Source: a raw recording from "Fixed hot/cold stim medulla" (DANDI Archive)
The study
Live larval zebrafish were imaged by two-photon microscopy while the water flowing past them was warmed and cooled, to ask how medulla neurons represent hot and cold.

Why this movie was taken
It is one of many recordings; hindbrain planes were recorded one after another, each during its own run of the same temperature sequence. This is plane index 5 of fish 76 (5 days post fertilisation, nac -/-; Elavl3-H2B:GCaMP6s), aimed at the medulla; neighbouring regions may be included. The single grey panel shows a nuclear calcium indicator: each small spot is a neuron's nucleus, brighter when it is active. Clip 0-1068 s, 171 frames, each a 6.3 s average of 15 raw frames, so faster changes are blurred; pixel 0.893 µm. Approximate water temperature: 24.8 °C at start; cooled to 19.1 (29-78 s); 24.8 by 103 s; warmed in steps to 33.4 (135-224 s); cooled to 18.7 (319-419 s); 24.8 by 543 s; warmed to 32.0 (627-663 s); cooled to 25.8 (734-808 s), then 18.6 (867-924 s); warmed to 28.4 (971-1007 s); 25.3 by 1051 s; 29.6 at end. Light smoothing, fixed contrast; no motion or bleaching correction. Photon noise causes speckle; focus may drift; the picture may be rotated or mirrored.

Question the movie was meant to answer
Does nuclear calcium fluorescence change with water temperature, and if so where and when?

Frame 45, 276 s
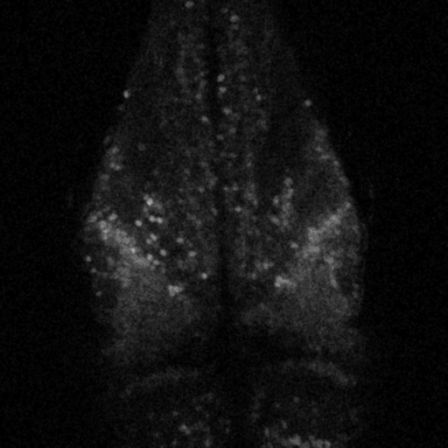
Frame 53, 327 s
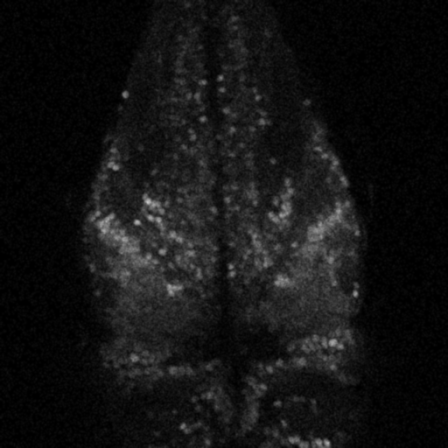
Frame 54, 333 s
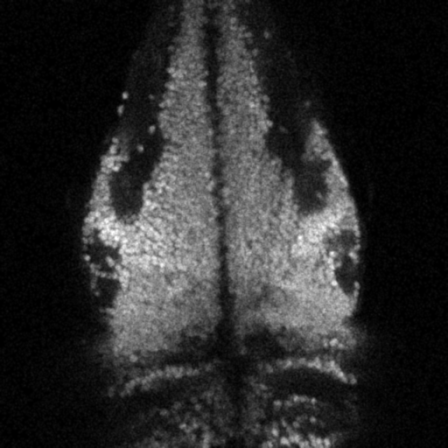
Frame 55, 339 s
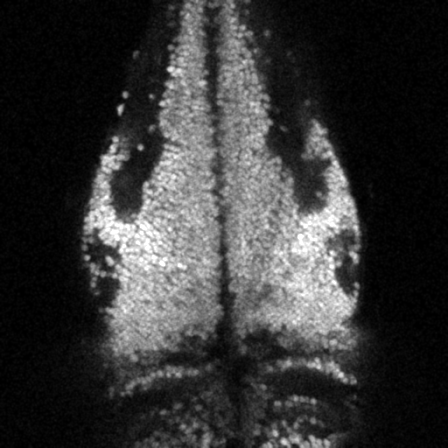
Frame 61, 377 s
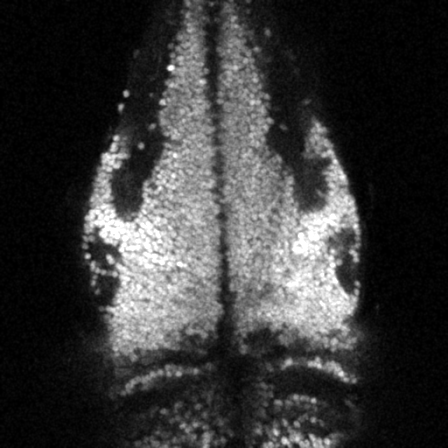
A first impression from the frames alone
Surge appears to travel from the midbrain side toward the cord within seconds. Seen: at 333 s midbrain nuclei had made most of their rise (about 80% in the notes), the broad end about two thirds and cord-end nuclei about 40%. Crossing the field in seconds would be faster than classical spreading depolarization, known to move at millimetres per minute, and fits fast synaptic seizure spread better. A difference in loading rate could mimic travel.

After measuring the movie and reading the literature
Brain-wide calcium surges reach the cord end last
In one fish larva, all three recorded brain-wide calcium surges reached the spinal-cord end of the hindbrain roughly one to two seconds after its front part, and in two of the three the midbrain led by a further four to five seconds; what drives the surges was not tested.

Two tests this claim needs could not be run: the raw 0.42 s frames, which would show a moving front, and an electrical recording, which would show depolarization. What follows is order of recruitment, in one fish.

At about 333 s nearly all imaged neurons lit up within two averaged frames; 662 of 679 nuclei at least doubled, as did 310 of 351 spots chosen before the surge. The first reader saw the rise less complete at the cord end. That is right: cord-end rows had 41-44% of their rise in frame 54, anterior hindbrain up to 69% and midbrain about 73%, with one front-edge band out of order at 59%. The cord end lags the anterior hindbrain by 1.6 s (53 of 55 nuclei later). But in this movie the midbrain does not measurably lead: 0.1 s, CI -0.1 to 0.7, 36 of 67 nuclei.

Plane 7 of the same fish surged twice. There the midbrain fills while the hindbrain is still dark, leading by 3.8 and 5.0 s (116 of 123 and 121 of 122 nuclei earlier), and the cord end follows 2.1 and 2.2 s later. So a late cord end holds in 3 of 3 surges and a midbrain lead in 2 of 3. Four other movies, including two planes of this fish, did not surge.

Could processing produce it? Averaging into 6.3 s bins blurs the order and turns onset differences into brightness fractions, but cannot put the midbrain a bin ahead. Raster delay adds at most 0.42 s; clipping, brightness and normalisation were varied. The weakest result is the cord-end lag in plane 7's first surge, 0.9 s under the strictest settings, and there a difference in rise rate explains the hindbrain part slightly better than onset. With the midbrain included, common onset fits plane 7 4 to 14 times worse. Only one optical plane was imaged per surge, so the origin may lie elsewhere.

The first reader's mechanistic step fails. The field is 0.4 mm long, and spreading depolarization at a published mouse speed of 2.2 mm/min would cross it in about 11 s. Overall speeds here are 2.6, 3.2 and 11.4 mm/min. Some fit, others are faster; speed does not decide between spreading depolarization and seizure. The large lag at the midbrain-hindbrain border also suits stepwise recruitment of regions.

The nearest paper opened reports anterior-to-posterior recruitment in PTZ seizures of larval zebrafish; others describe the opposite direction. What is left as new is a reversible case with no recorded drug during thermal stimulation. Temperature as the cause is untested, and the fish's health is unknown.

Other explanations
1) Same onset, different rise rate (about 8% for the whole order). Against: with midbrain, common onset fits plane 7 4.4 and 14 times worse; plane 7's second surge also 2.2 times worse in hindbrain alone. For: plane 7's first surge, hindbrain alone, slightly favours rise rate (ratio 0.86; onset preferred in 20% of resamples); plane 5 only weakly favours onset.
2) Raster delay, clipping, brightness, motion (below 5%). Lags survive brightness matching and stricter clipping; raster adds at most 0.42 s. Weakest case: plane 7 first surge, strict clip and plateau normalisation, ant->cord 0.89 s (CI 0.52-1.30), close to the 0.51 s null limit.
3) Stepwise recruitment of regions instead of one travelling front (about 40%, compatible with either mechanism). For: plane 7 lag across the midbrain-hindbrain border (4-5 s over about 107 µm) exceeds that within the hindbrain (2 s over about 213 µm); plane 5 has no border lag; little ordering inside anterior hindbrain (rho 0.23, 0.06, -0.21).
4) Fast generalized seizure (about 40%). For: PTZ seizures in zebrafish run anterior-to-posterior. Against: multi-second lags and a plateau of a minute or more; 6.3 s bins would hide rhythmic discharge.
5) Dying or ischaemic wave (about 5%). Against: plane 5 returns to baseline, and the published cardiac-arrest wave runs hindbrain to midbrain. Health of the fish is unknown.

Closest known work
Nearest: PMC6424556 (opened, passages). PTZ seizures in larval zebrafish, conserved anterior-to-posterior recruitment, 30 events in 7 fish. Same: larval zebrafish, direction, generalized calcium rise. Differs: convulsant drug; lags normalised in the passages read. Left as new: a drug-free case during thermal stimulation, sustained plateau, lags in seconds.
PMC5583756 (opened): calcium wave after cardiac arrest in larval zebrafish; hindbrain to midbrain, with calcium overload.
PMC9139036 (opened, passages): two-photon light-sheet imaging of PTZ seizures; mentions a caudo-rostral ictal wave, the opposite direction.
PMC12540463 (opened, passages): KCl-evoked SD in zebrafish tectum ex vivo; fish tectum supports SD; no thermal trigger in the passages read.
PMC10445687 (opened, passages): hyperthermic seizure and later SD in Scn1a mice; SD 2.2 mm/min.
PMC8044138 (opened, passages): SD ending focal seizures in mouse; background.

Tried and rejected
Raw unaveraged frames, the first reader's test, were not available.
Plane-wave fits per nucleus: speed depends on the onset model (8.5 versus 33.5 mm/min, hindbrain, plane 7 first surge), so only region-to-region lags are used.
Fitting onset and rise rate for each nucleus: the two trade off with 6.3 s bins.
Brief bright events in fish 89 and 91 as extra cases: in fish 89 four events peak for 1-2 frames in the middle bands and leave the anterior band nearly flat; in fish 91 one event (frame 35) does involve the anterior band and lasts several frames, but rises only modestly (0.25 to 0.41 there). Neither is a sustained surge.
Recovery as a second front: plane 5 recovers first at the cord end (about 402 s, against 459-478 s in anterior hindbrain), but this overlaps changing temperature and is not read as propagation.

